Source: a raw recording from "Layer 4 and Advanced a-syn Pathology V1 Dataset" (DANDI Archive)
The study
Alpha-synuclein preformed fibrils, which seed Lewy-like aggregates, were injected into mouse primary visual cortex (V1). Neuronal calcium was then imaged in vivo, in layer 4 (Scnn1a-Cre:GCaMP8s mice, 3-6 months after injection) and at an advanced stage (Thy1-jRGECO1a mice, 11-13 months).

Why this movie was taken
It is one of many runs, not chosen for what it shows. It is a spontaneous activity run from live Thy1-jRGECO1a mouse 1159, 13 months after injection; the file does not say whether this mouse got fibrils or was a control. Two-photon imaging of jRGECO1a, a red calcium indicator in excitatory neurons that brightens when they fire; it does not label aggregates. Left: fluorescence, fixed contrast. Right: dF/F of the same field against each pixel's 30th percentile in the clip, black 0% to white +21%; fine speckle is noise and embossed edges are tissue motion. The clip covers 0 to 59.6 s in 150 frames, each averaging 4 raw frames taken at 10 Hz (raw frames 1610-2209 of 3005), so fast events are blurred. Frames were rigidly aligned and smoothed in time and space; bleaching was not corrected. Spatial scale and imaging depth are not given; the view may be rotated or mirrored.

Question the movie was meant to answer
What spontaneous calcium activity, if any, is seen in this V1 field, where and when?

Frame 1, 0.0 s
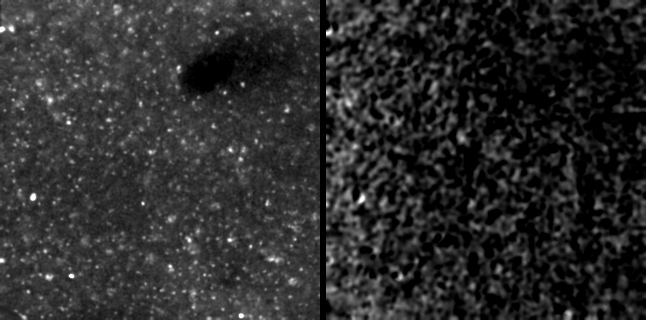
This is living visual cortex of an aged mouse, where excitatory neurons carrying jRGECO1a run their somata, dendrites and axons through a dense neuropil supplied by blood vessels. When a neuron fires, calcium enters through voltage-gated channels and binds the indicator, which brightens within a fraction of a second and fades quickly: in V1 of Thy1-jRGECO1a lines the signal halves within about 0.1 to 0.2 s of its last peak (PMC6181368). Cortex normally stays active without a stimulus, through recurrent and thalamic input and changes in arousal, so this run asks which cells or processes fire on their own, and whether they do so singly or together.

The tissue here is mostly a fine, diffuse neuropil without clearly outlined somata, and the unlabelled dark oval with a shadowed flank is probably a blood vessel. The many compact bright puncta could be cut dendrites or boutons, but jRGECO1a is known to collect in lysosomes (PMC4846379), and lipofuscin-like autofluorescence builds up in old mouse neurons (PMC10067636), so steady brightness need not mean activity; nor can they be read as alpha-synuclein aggregates.

At this moment the network looks quiet: dF/F is mostly speckle, with no convincing cell-shaped transient. The neuropil along one side is slightly raised, which could be weak shared activity, bleaching or a small focal shift. The strongest spot sits on a bright punctum with a dark edge, so it is probably motion.

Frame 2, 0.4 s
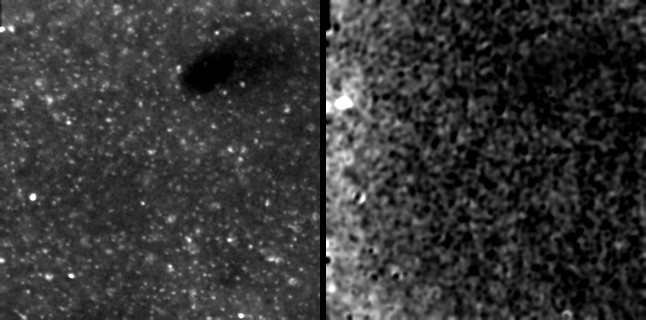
One neuron, or a piece of one, has probably fired. Within a single 0.4 s step, a compact oval near the side of the field where neuropil was already raised goes from background to beyond the +21% ceiling, to nearly half again its resting brightness, and a faint patch brightens at the same place in the raw fluorescence. It is broader than most puncta and lacks the dark partner edge that still marks the displaced punctum farther along that side, so calcium entry during a spike or short burst fits better than motion. With no scale, I cannot tell a small soma from a thick dendrite cut across. A second bright spot beside it, cut off by the field edge, could belong to the same cell.

The surrounding neuropil also rises, strongest at that edge and fading within the outer third of the field. Bleaching, which I suggested earlier, cannot produce a rise this fast. Shared activity in many fine axons and dendrites is possible, but a tilt or focus shift could also give such an edge-weighted gradient. The next frames should separate them: after firing stops, a jRGECO1a signal should be gone within about a second.

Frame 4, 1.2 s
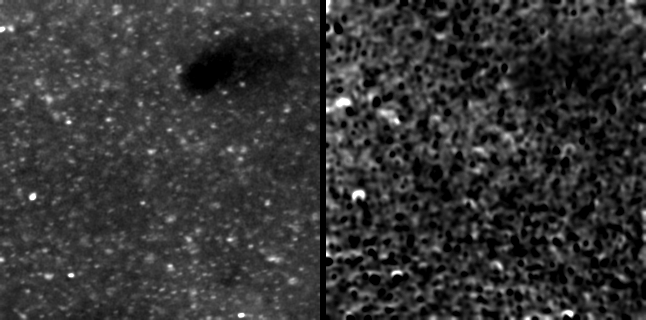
The neuron or process that fired is probably clearing its calcium. The compact oval peaks at 0.8 s, more than half again as bright as at rest, then loses about half of that excess by 1.2 s without vanishing. That suits firing that stopped near 0.8 s: the signal in Thy1-jRGECO1a neurons of V1 halves within about 0.2 s (PMC6181368), and averaging stretches so quick a fall. The spot cut off by the field edge rises and falls with the oval, so both probably belong to one cell.

The evidence is weakened because the brain moves at the same time. Bright puncta now carry a bright crescent on the same side, with dark on the other, and look smeared in the raw view, so the tissue has shifted, perhaps as the mouse moved. Small puncta have lost about 30% of their peak brightness by 0.8 s. The edge-weighted neuropil glow is still full then, and nearly halves by 1.2 s although the blur is unchanged, so blur alone does not set it. Brief shared input near the active process is possible; a tilt could also weight one edge.

A small elongated patch newly brightens just inward of the oval. It lies by existing puncta, so I would not yet count it as a second active cell.

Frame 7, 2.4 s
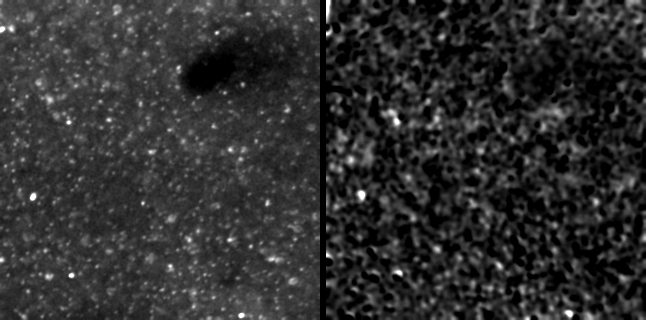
The neuron or process that fired has returned to rest: its compact oval, still bright at 1.2 s, is lost in the background by 1.6 s and does not come back by 2.4 s. The whole episode lasted about a second, which suits a short burst followed by calcium clearance, and so steep a fall is within the fast kinetics reported for Thy1-jRGECO1a mice. Small puncta are still about a quarter dimmer than normal at 1.6 s, so the oval goes out before the tissue recovers. A structure briefly shifting into focus remains possible but looks less likely.

The tissue settles only slowly, as the crescent on the large bright punctum fills into a compact spot and most other motion edges fade. The neuropil dims a little overall, with no organised wave or shared rise.

The elongated patch further inward peaks at 1.6 to 2.0 s, after the oval has gone, and fades slightly by 2.4 s. Its brightest end sits on a steady punctum, and the large punctum stays raised too, so a small residual shift in position or focus is likelier than firing. A diffuse patch beside the vessel also brightens, from almost nothing at 1.6 s to about 5% above its surroundings at 2.4 s. Out-of-focus activity could do this, but so could the change of focus then under way.

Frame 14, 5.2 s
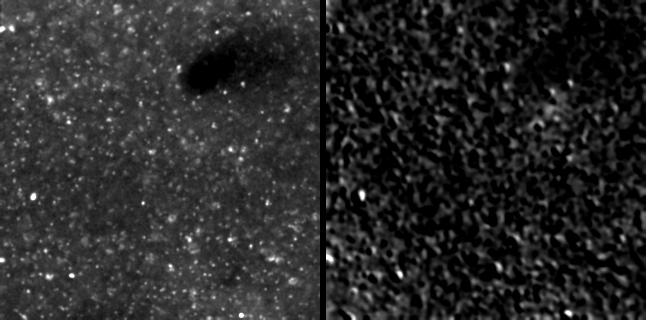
A small patch of tissue just beside the vessel may be weakly active, but the evidence is ambiguous. Its diffuse glow is already clear at 2.4 s, dips near 3.6 s, peaks about 6% above its surroundings at 4.4 s and has lost about half of that by 5.2 s. Swings this slow outlast a single jRGECO1a response, so if this is calcium, it probably reflects repeated low-rate firing in an out-of-focus cell or a local cluster of fine processes.

The tissue is shifting too, since puncta across the field gain parallel bright and dark edges. The shift is well under a punctum's width, however, and the small puncta have regained their normal peak brightness, so blur is not the cause. The vessel's shadowed flank brightens and dims with the patch instead of oppositely, which argues against a shadow simply sliding away; a small change in depth remains possible.

The elongated patch from earlier is gone by 3.2 s, which fits brief displacement. The neuropil lifts by under 1% at 4.0 to 4.4 s and falls back by 5.2 s. A sideways shift would not raise the field as a whole, so weak shared firing or a depth change could explain it. The neuron or process that fired earlier stays silent.

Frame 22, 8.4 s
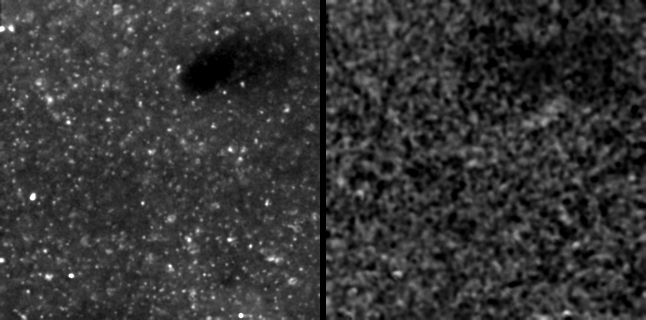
The patch of tissue beside the vessel stays weakly bright and keeps fluctuating. It weakens to about 2% above its surroundings at 5.6 s, reaches about 5% at 6.4 s, falls to about half of that by 7.2 s, and is fainter and narrower in outline at 8.4 s. At 6.4 s the large puncta are dim and the motion edges weak, yet the patch stands out, so lateral displacement alone explains it poorly. Low-rate firing in an out-of-focus cell or in fine processes is possible, but so is a slow change in focus. There is no isolated sharp onset to decide it.

The large puncta brighten and dim together, which points to tissue movement rather than separate cells firing.

At 8.4 s the neuropil lifts across the whole field, nearly doubling its excess over the resting level within 0.4 s, as the motion edges soften. Small puncta are as sharp as usual, so this could be the start of shared input to many fine axons and dendrites, although a small depth change is not excluded. No discrete cell fires convincingly.

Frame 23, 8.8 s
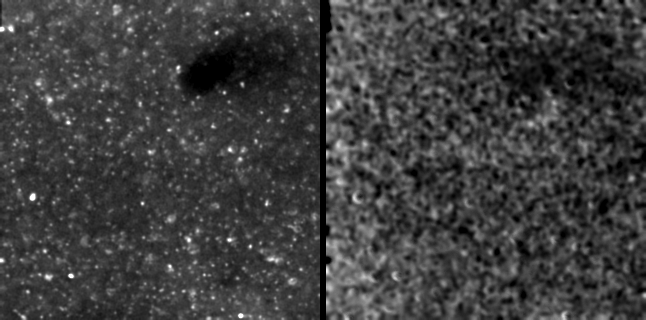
The neuropil lift that began at 8.4 s grows within 0.4 s and may be shared firing in many fine axons and dendrites. It now stands about 5% above its resting level, up from about 2% at 8.0 s. The gain is strongest along one side of the field, as at 0.4 s, but unlike that glow it reaches the opposite side too.

Large puncta there change in the same step from compact bright caps to thin crescents, all bright toward that side and dark on the other, so the tissue has shifted in a new direction. The shift is only a small part of a punctum's width, and small puncta keep about 98% of their peak brightness, so neither displacement nor blur explains the rise well. The puncta gain a few percent in total light, so a slight tilt or depth change may contribute, above all to the gradient. Bleaching cannot, because it would not produce a fast rise. Movement and cortical activation often come together in awake mice, so a change in arousal could drive both.

The patch beside the vessel stands out less from the raised neuropil around it. The vessel's shadowed flank also rises, though dim tissue looks dark in dF/F. No compact cell or process fires convincingly.

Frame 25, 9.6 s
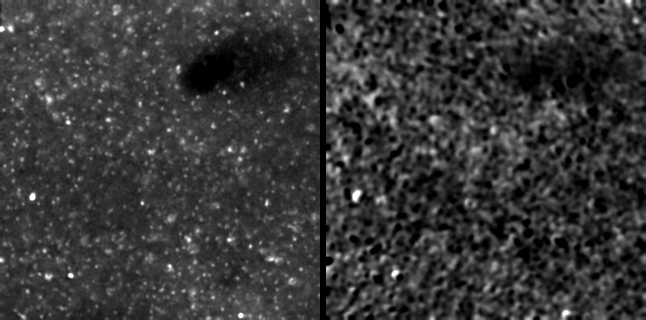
The neuropil stays active-looking through 9.2 s and begins to wane by 9.6 s, with no clear new firing of a single cell. It has then lost about a third of its rise, most of it along the side that was brightest, and remains well above the level before 8.4 s. After a single volley jRGECO1a should dim faster than this, so if the signal is calcium, many fine axons and dendrites are still receiving weaker input.

The tissue also moves further, which makes this less certain. Some small puncta become dark spots in dF/F and look softer in the raw view, while the large puncta fill from crescents into bright spots with dark flanks. Opposite changes in neighbouring structures suggest a sideways shift, probably with a little focus change. The small puncta lose only about 5% of their peak brightness, far less than at 0.8 to 1.2 s, so blur is a minor influence here; a slight change in depth could still sustain part of the glow.

The patch beside the vessel is harder to pick out because the neuropil around it is raised, but it remains slightly brighter than that neuropil.

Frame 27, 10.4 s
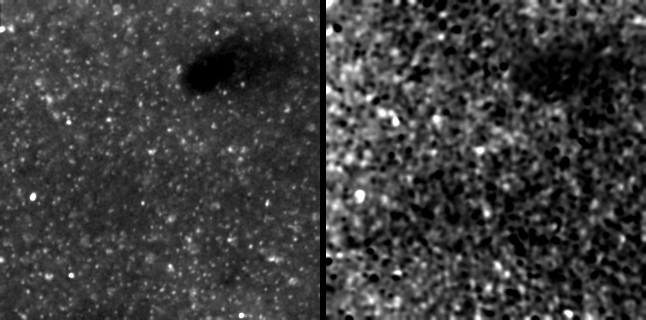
The tissue is probably shifting in depth, which explains much of what brightens here. Over 0.8 s the neuropil glow returns along the same side as at 0.4 and 8.8 s, while the opposite side hardly changes and stays above its resting level. Small puncta lose over a tenth of their peak brightness on both sides of the field, and particular spots brighten while others turn into dark spots. Axial movement of a few microns does this to structures smaller than the optical section (PMC7318612). Calcium entry would not dim puncta, although firing confined to neuropil at that edge could add to the glow.

The best candidate for activity is a short, curved chain of puncta on the raised side, faint at 9.6 s, clearer at 10.0 s and near the ceiling by 10.4 s. A dendrite or axon segment firing repeatedly could do this. But its brightest end is the same punctum that carried the elongated patch at 1.2 to 2.4 s, also when puncta were blurred, and isolated puncta elsewhere brighten at the same pace, so refocusing is likelier. If it outlasts the neighbouring puncta as the tissue settles, firing becomes more credible.

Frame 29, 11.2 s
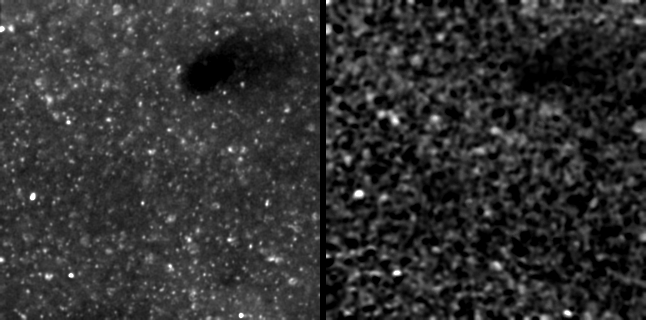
The tissue is probably returning toward its usual depth, and the field looks quieter, with no new neuron clearly firing. The edge-weighted neuropil glow weakens by 10.8 s and has lost more than half by 11.2 s. The opposite side fades too, more gently, so the whole field declines together instead of two halves levelling out, and a simple tilt rocking back is a poor description. Small puncta regain most of their sharpness over the same frames, which suits a depth shift reversing. A field-wide decline could also be waning input to many fine axons and dendrites.

The curved chain does not stand apart from its neighbours. It holds through 10.8 s, then begins to dim by 11.2 s in step with the isolated punctum beside it and others nearby. Calcium clearing from one dendrite or axon would not require separate structures to follow the same course, so refocusing is the better reading. Large puncta remain bright, so the return is incomplete.

Two soft patches stand out faintly at 11.2 s, one beside the vessel and one at the far edge of the field. They could be weakly active out-of-focus cells, but they are too faint to call.

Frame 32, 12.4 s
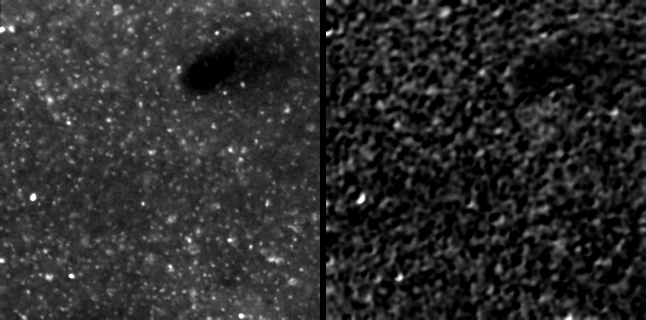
The neuropil continues toward a low level and no neuron clearly fires. Its residual glow fades between 11.2 and 12.0 s, and the curved chain thins and nearly vanishes with its neighbours, which strengthens the refocusing reading over dendritic or axonal firing. The soft patch at the far edge is also lost, so it gives no support for an active cell there.

The tissue is not yet at rest but is shifting sideways. The large punctum changes from a compact spot to a crescent by 12.0 s, with its bright edge now facing inward, and fine diagonal embossing spreads across the field by 12.4 s.

The patch beside the vessel persists: it fades by about a third but stays diffusely brighter than the neuropil around it. Slow, low-rate firing in an out-of-focus cell or a local cluster of processes could do this. A change in depth is still possible.

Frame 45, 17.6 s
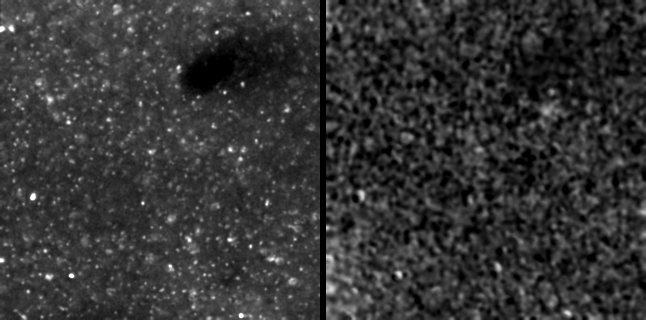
The neuropil brightens briefly twice, and the second rise is a good candidate for shared activity, though neither shows a neuron clearly firing. The first, at 13.2 s, is broad and strongest around the patch beside the vessel. The large puncta dim in the same step and the diagonal embossing gives way to softer texture, so a position or focus change probably contributes. By 14.0 s the embossing is back and the lift mostly gone.

The tissue is then steadier, and its neuropil sits at a low from about 14.8 to 16.4 s. Over the next 1.2 s it rises by about 2.5%, in every part of the field and most strongly at one corner. The large puncta hardly change between 16.8 and 17.6 s, and small puncta stay fully sharp, so displacement and blur explain this poorly. Many fine axons and dendrites firing together could do it, but the corner weighting and faint ripples there leave a local tilt or depth shift possible.

The patch beside the vessel nearly disappears at 15.2 s, then returns as a smaller, brighter spot over about 2 s. Intermittent firing in an out-of-focus cell remains possible, unproven without a sharp onset.

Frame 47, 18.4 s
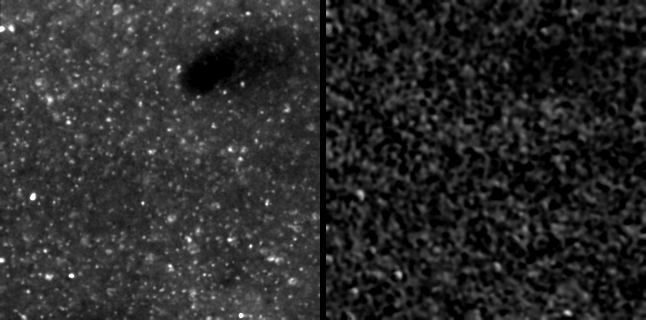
The neuropil returns to a low level within about 0.8 s, the behaviour expected if many fine axons and dendrites had fired together briefly and then cleared their calcium. The broad glow is weaker by 18.0 s and almost gone by 18.4 s, while the large puncta keep nearly the same position and shape. That steadiness makes this rise a better candidate for shared activity than the earlier edge-weighted ones.

The corner is less convincing. Its extra glow lasts through 18.0 s together with faint parallel ripples, and both vanish by 18.4 s as the dark edge beside one large punctum softens. A small tilt or depth shift probably supplied part of the signal there, and may have contributed elsewhere.

The patch beside the vessel dims with the neuropil, from a compact spot to a faint, diffuse area. Because the two fall together, this return gives little support for an independently firing cell. No discrete neuron clearly activates.

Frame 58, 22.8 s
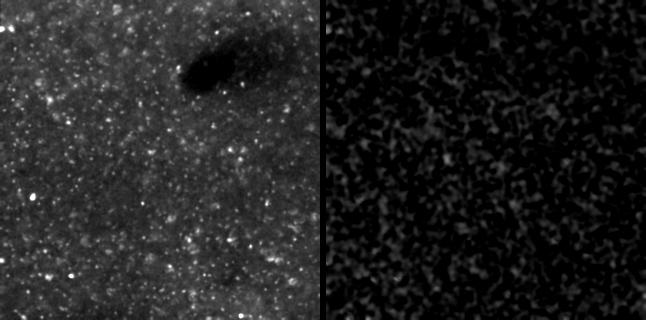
The network quietens: neuropil activity sinks to one of its lowest levels so far and no neuron or process clearly fires. On the way, a faint haze rises and falls across the whole field between 19.2 and 20.8 s. It reaches only about 1%, but it builds over several frames, appears everywhere in the field and comes without loss of sharpness or new motion edges, so a weak shared response in many fine axons and dendrites is a fair reading.

The tissue is also at its steadiest. The large puncta keep their shape and lose their excess brightness by about 21 to 22 s, so their earlier signal is better explained by displacement than by firing. The decline in neuropil to 22.8 s fits reduced background firing, though slow bleaching or a small focus drift could contribute.

The patch beside the vessel brightens again at 21.2 to 21.6 s, to about 4% above its surroundings, within 0.8 s and while the neuropil as a whole is falling, then fades. Its return in still, sharp tissue makes motion or blur a poorer explanation and gives modest support to brief firing in an out-of-focus cell or local cluster of processes. A small spot at 22.8 s is too faint to count.

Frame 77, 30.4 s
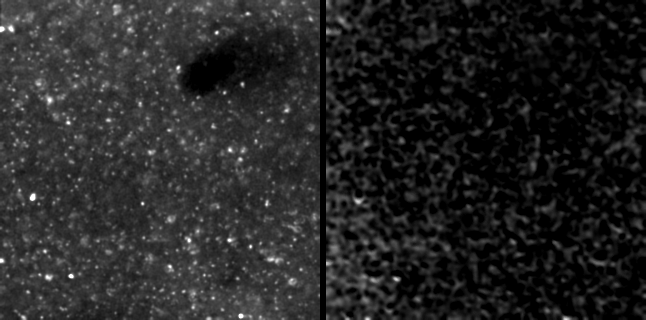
The network stays quiet until about 26.8 s, then the neuropil on the side with the large puncta brightens in two separate episodes, with no single neuron clearly firing. The first, at 28.0 s, is weak, about 1% over the field and two to three times that at the side. It has gone by 29.2 s, and a second of similar size at 30.4 s is more confined to the edge and nearby corner.

The large puncta carry distinct crescents, all bright on the same flank, so the tissue has drifted slightly sideways. The drift hardly changes through the first rise and fall, and the crescents remain at 29.2 s while the neuropil is dark, so sideways displacement does not set the glow. Small puncta keep 98 to 100% of their peak brightness, which makes blur or a large depth change unlikely. Brief shared firing in fine axons and dendrites near that edge fits both episodes. The edge weighting repeats the pattern of 0.4 and 10.4 s, however, and the crescents are strongest at 30.4 s, so a slight tilt is still possible, especially for the second.

The patch beside the vessel does not reappear clearly.

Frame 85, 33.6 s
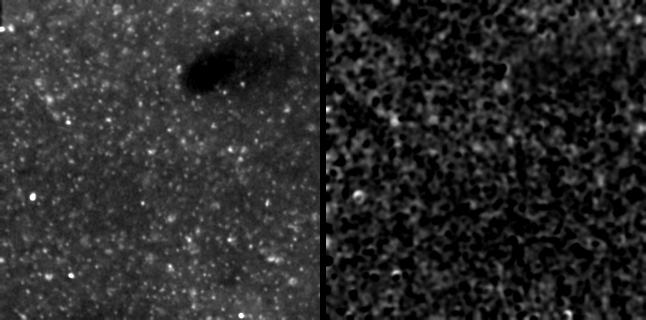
The mouse's brain probably moves sharply by 33.2 to 33.6 s, so the field-wide neuropil rise is weak evidence of network firing. The earlier edge-weighted glow holds through 30.8 s and fades by 31.6 s, while the large puncta keep their crescents. Brief shared firing could clear this way, but so could a tilt or depth change. Those crescents then turn to a new side at 32.0 to 32.4 s, with diagonal embossing but little neuropil signal, so sideways displacement alone does not raise it.

The neuropil lifts broadly by 33.2 s. By 33.6 s many small puncta are dark spots in dF/F and softer in the raw view, about 16% below their normal peak, and the largest gains a bright ring. Defocus or motion blur spreads light from puncta into their surroundings in this way; calcium entry would not dim the puncta. Sideways blur only redistributes light, however, and the whole field is nearly 2% brighter, so a depth change or a neuropil response linked to movement must add to it. Bright spots within the field mostly sit on existing puncta, and no neuron clearly fires.

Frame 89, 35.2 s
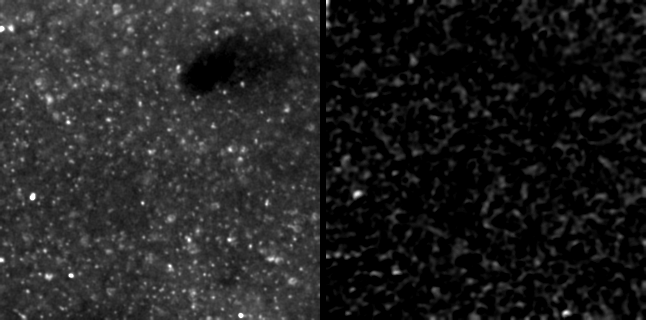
The neuropil rise ends as quickly as calcium clearance from many fine axons and dendrites would allow, and the tissue is returning toward its usual position at the same time. The glow is strongest at 34.0 to 34.4 s, falls sharply by 34.8 s and is gone at 35.2 s. The dark spots left by small puncta fade more slowly: these puncta are still about 16% below normal at 34.8 s and 10% below at 35.2 s. The blur therefore outlasts the glow, so it cannot account for all of it. A depth shift that reversed first, or brief firing linked to movement, could supply the rest.

The best candidate for discrete activity is a compact spot in the raised neuropil, which peaks at 34.0 to 34.4 s and vanishes by 35.2 s. That timing suits a brief burst in a dendrite or bouton, but the spot is the bright end of the curved chain that appeared during the blur at 1.2 to 2.4 s and 10.4 s, and a softer neighbour, also on a punctum, follows the same course. Displacement is likelier. The oval that fired at the start does not reappear under this similar blur, which supports reading that event as calcium.

The patch beside the vessel rises and fades with the neuropil, so it gains no support as an independent cell. The largest punctum stays bright, so the tissue has not fully settled.

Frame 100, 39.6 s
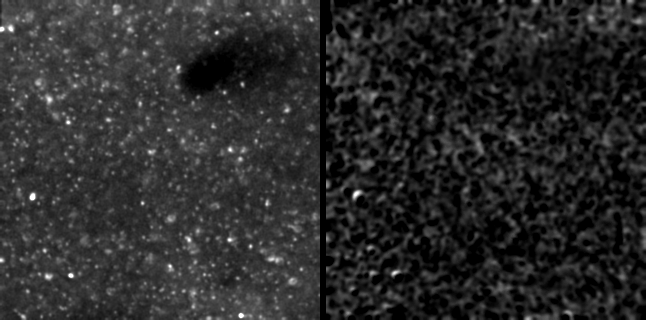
No neuron clearly fires; the network stays near its resting level until the neuropil lifts at the end, and brain movement probably explains much of that lift. The neuropil is quiet at 35.2 to 36.0 s, rises slightly at 36.8 s, mainly in the half of the field containing the vessel, and falls back by 37.6 s. A weak rise returns there by 38.8 s and spreads across most of the field by 39.6 s.

Brief shared firing in many fine axons and dendrites could rise and clear this way. However, the largest punctum keeps turning its bright edge to a new side, so the tissue has not settled. By 39.6 s that edge is strong again and many small dark spots pepper the raised neuropil, as at 33.6 s. Defocus or motion blur would spread light out of puncta in this way; calcium entry would not. The earlier, smaller rises lack such clear dark spots, but they are barely above the flicker.

The patch beside the vessel does not stand out, so it still gains no support as an active cell.

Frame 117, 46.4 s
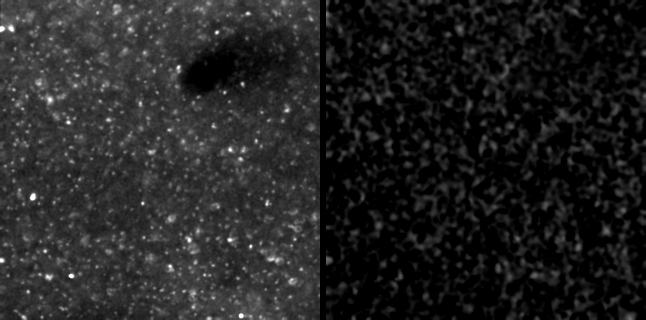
The neuropil rises twice and then subsides over several seconds, but movement accompanies both rises. The first peaks at 40.0 s, nearly 3% above the resting level and weighted toward the half of the field containing the vessel. Small puncta are about a tenth dimmer than normal, and the curved chain lights up at 40.0 to 40.8 s with other scattered spots on existing puncta, as it did during earlier depth shifts. A change in focus is therefore the likelier cause, and a compact spot left at 40.8 s is the end of that chain.

The second rise, at 41.6 to 42.4 s, is equally high and broader, and the chain is absent, so it is the better candidate for shared firing. Even so, the small puncta dim by a tenth again at 42.0 s as the tissue jumps sideways, so this is not activity in still tissue.

From 42.8 s the puncta are sharp, while the neuropil is still nearly 2% up, and it falls back to rest only by about 46.4 s. That is much slower than clearance after one burst, so waning input to many fine axons and dendrites or a slow focus drift is likelier. No neuron clearly fires.

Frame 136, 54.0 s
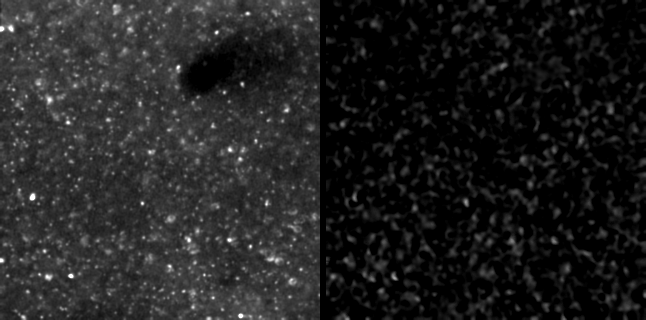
The network is at its quietest here, and no neuron or process clearly fires. The neuropil stays near its resting level from 46.4 to 48.8 s, sinks nearly 2% to a low at 50.8 to 51.2 s, recovers almost fully by 52.4 s, and sags slightly again by 54.0 s. Bleaching cannot reverse, so it does not explain the dip. A drop in background firing across many fine axons and dendrites is possible, since resting neuropil fluorescence includes some ongoing activity. The dip appears in both halves of the field to nearly the same depth, which a tilt would not produce. Small puncta soften by only a few percent at the low, so a slight depth drift remains possible.

The large puncta stay nearly steady, with only thin bright edges on two of them at 54.0 s, so lateral movement is small. The few brighter specks do not persist from frame to frame, and the patch beside the vessel stays silent. Even in fairly still tissue, then, no discrete spontaneous activity stands out.

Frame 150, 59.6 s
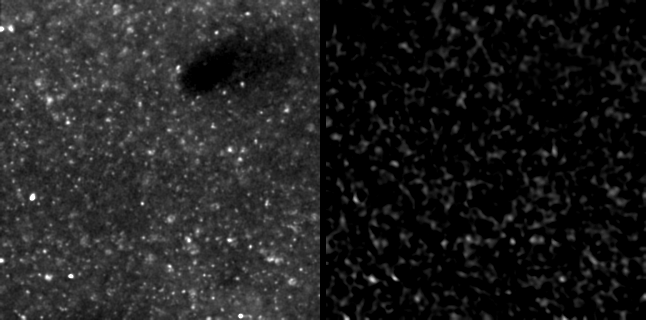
The network ends the clip quiet: neuropil stays near or below its resting level, and no neuron or process clearly fires. The small lifts at 56.0 and 57.6 to 58.8 s are under 1%, and a diffuse patch on the vessel's side of the field at 56.0 s is gone by 56.8 s, so I would not call it a cell. Two spots that brighten together at 57.6 to 58.8 s sit on existing puncta, while other puncta keep thin bright edges, so a small tissue shift explains them better than paired firing.

Over the minute, the compact oval at 0.4 to 0.8 s remains the only good candidate for discrete firing. The best for shared activity are the neuropil rises at 8.4 to 9.2 s, the largest, and 17.6 s, both while small puncta stayed sharp; the rises at 33.2 to 34.4 s and 40.0 to 42.4 s came with blur. Sparse firing is not proof of silent neurons: few somata are evident here, averaging weakens brief events, and slow bleaching could deepen the late low. Nothing here can be attributed to fibrils.

